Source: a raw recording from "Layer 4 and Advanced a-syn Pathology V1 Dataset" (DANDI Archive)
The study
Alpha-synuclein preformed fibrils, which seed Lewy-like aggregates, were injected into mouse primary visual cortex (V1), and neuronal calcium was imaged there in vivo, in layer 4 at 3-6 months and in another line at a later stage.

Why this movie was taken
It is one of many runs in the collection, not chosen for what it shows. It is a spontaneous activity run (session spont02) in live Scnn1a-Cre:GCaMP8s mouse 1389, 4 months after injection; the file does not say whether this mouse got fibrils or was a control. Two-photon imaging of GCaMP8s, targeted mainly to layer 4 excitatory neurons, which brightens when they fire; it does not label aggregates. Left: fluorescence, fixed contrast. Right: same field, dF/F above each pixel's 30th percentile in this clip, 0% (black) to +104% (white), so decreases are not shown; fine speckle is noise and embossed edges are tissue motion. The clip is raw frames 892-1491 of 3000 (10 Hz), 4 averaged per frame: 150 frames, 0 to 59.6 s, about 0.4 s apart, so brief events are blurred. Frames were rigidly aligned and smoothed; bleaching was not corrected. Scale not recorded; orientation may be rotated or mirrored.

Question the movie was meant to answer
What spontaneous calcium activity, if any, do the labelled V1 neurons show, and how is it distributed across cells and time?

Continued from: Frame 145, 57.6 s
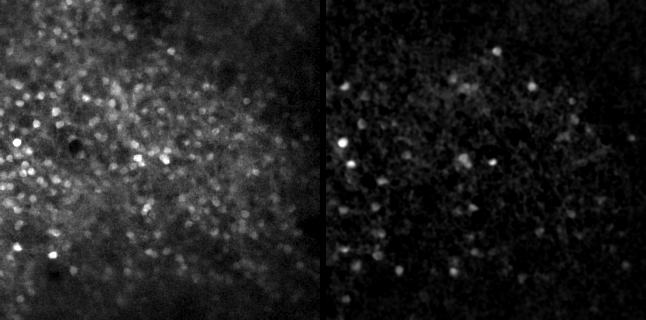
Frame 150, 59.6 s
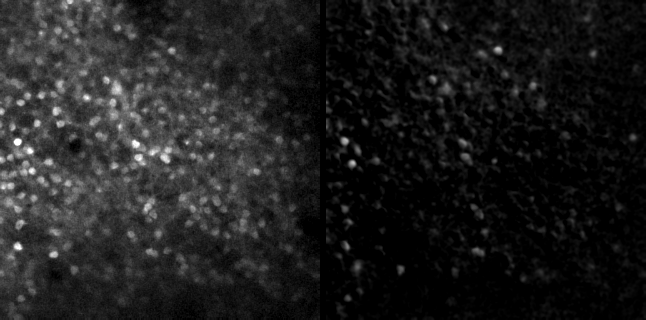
A weak, diffuse rise recruits a few more layer 4 neurons before the signal subsides. Neuropil climbs at 58.0 s, while several somata remain dark holes within it. By 58.4 s, a cell between the dominant neuron and its neighbour is on, as are one beside a margin cell and one in the neuropil patch seen at 57.6 s. That patch lingers around its soma at 58.8 s as background falls elsewhere, favouring some local synaptic input over focus change alone.

The dominant cell begins to dim at 58.0 s, even as the background rises, so its firing is probably slowing; it keeps about half its signal at 59.6 s. The isolated mid-band neuron brightens again at 58.0 s and then fades to a weak signal by 59.6 s, while one margin cell persists. The near-black field at 59.2 s and motion-like edges at 59.6 s suggest that tissue movement exaggerates the decline.

Over this minute, spontaneous firing stays sparse and changes hands, with brief co-activation and several long-active cells, but no clear population-wide burst. Without the treatment group, none of this can be attributed to alpha-synuclein.

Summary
Layer 4 excitatory neurons combine thalamic, recurrent and state-related input, and unlabelled inhibitory cells normally limit their firing. GCaMP8s reports the resulting calcium entry. Over this minute, small, changing sets of scattered neurons fired, from about four to thirty clearly raised somata at a time, while most neighbours stayed near baseline. A mid-band group rose together at 0.4-0.8 s, and about ten scattered cells were strong at 4.0-4.8 s. Diffuse rises at 11.2 and 12.8 s accompanied different somata. One sparse-side neuron stayed high from about 16 to 23.6 s while its neighbours came and went. Roughly ten mid-band cells rose moderately at 24.8-25.2 s. Neuropil and sparse-side somata rose together from 36.4 s. The widest co-activation, about thirty somata, came at 44.8-45.2 s, and several of its sparse-side members rose again at 47.2-47.6 s. A neuron at the densely labelled end switched on at 38.4 s and was still raised at the end. The neuropil signal rose and fell by about a tenth across the field, often within 0.4 s and without blur, so shared axonal and dendritic activity probably contributes more than focus change.

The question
The movie answers this partly. It clearly shows spontaneous calcium activity that is sparse, spread across the labelled band and different from moment to moment: the strong somata at 0.0, 13.6, 23.2, 36.4 and 59.6 s are largely different cells. Among responsive somata the longest event typically lasted about 3 s, but several cells held plateaus of 7-10 s and one about 21 s. Brief co-activation occurred at 0.4-0.8, 24.8-25.2, 36.4-37.2 and 44.8-45.2 s. At 44.8-45.2 s slightly more cells were active together than expected if their timing were independent, but there was no population-wide burst. The movie cannot give spike counts, firing order within 0.4 s, or a proven source for the field-wide fluctuations. Small tissue movements, largest after about 53 s, add false edges (59.6 s). The within-clip baseline could also hide cells active most of the time. Nothing here can be linked to alpha-synuclein.

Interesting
1. One neuron kept raised calcium for about 21 s (38.4-59.6 s), with a dip near 51 s and a decline from 58 s. This could mean persistent firing or, less likely, impaired calcium clearance; its faster dips, and other cells with plateaus near 10 s, favour firing. I am confident of the plateau but not its cause. Full-rate imaging of all 3000 frames, with targeted electrical recording, would separate these; known treatment groups would show whether such cells become commoner with fibrils.

2. Several sparse-side cells rose at 44.8 s, dimmed and rose again at 47.2-47.6 s, suggesting a local ensemble with shared thalamic or recurrent input. By 50.0 s the active set there had largely changed. Confidence is low to moderate, because two events could be chance. Motion-corrected traces compared with time-shuffled data over the whole run would test recurrence, and silencing thalamic axons would test the source.

3. Neuropil fluctuated across the field while different somata fired. Quiet, bright somata followed it less than proportionally and the image did not blur, so I favour shared axonal and dendritic activity over focus change, with moderate confidence; a brightness change may still add to it. Fluctuations of similar size occurred in another run of this mouse and in a second mouse. In layer 2/3 of V1, neuropil fluctuations are coherent over at least 200 micrometres and depend on brain state (PMC5519560). Pupil and running records, with a calcium-insensitive reference fluorophore, would test this.

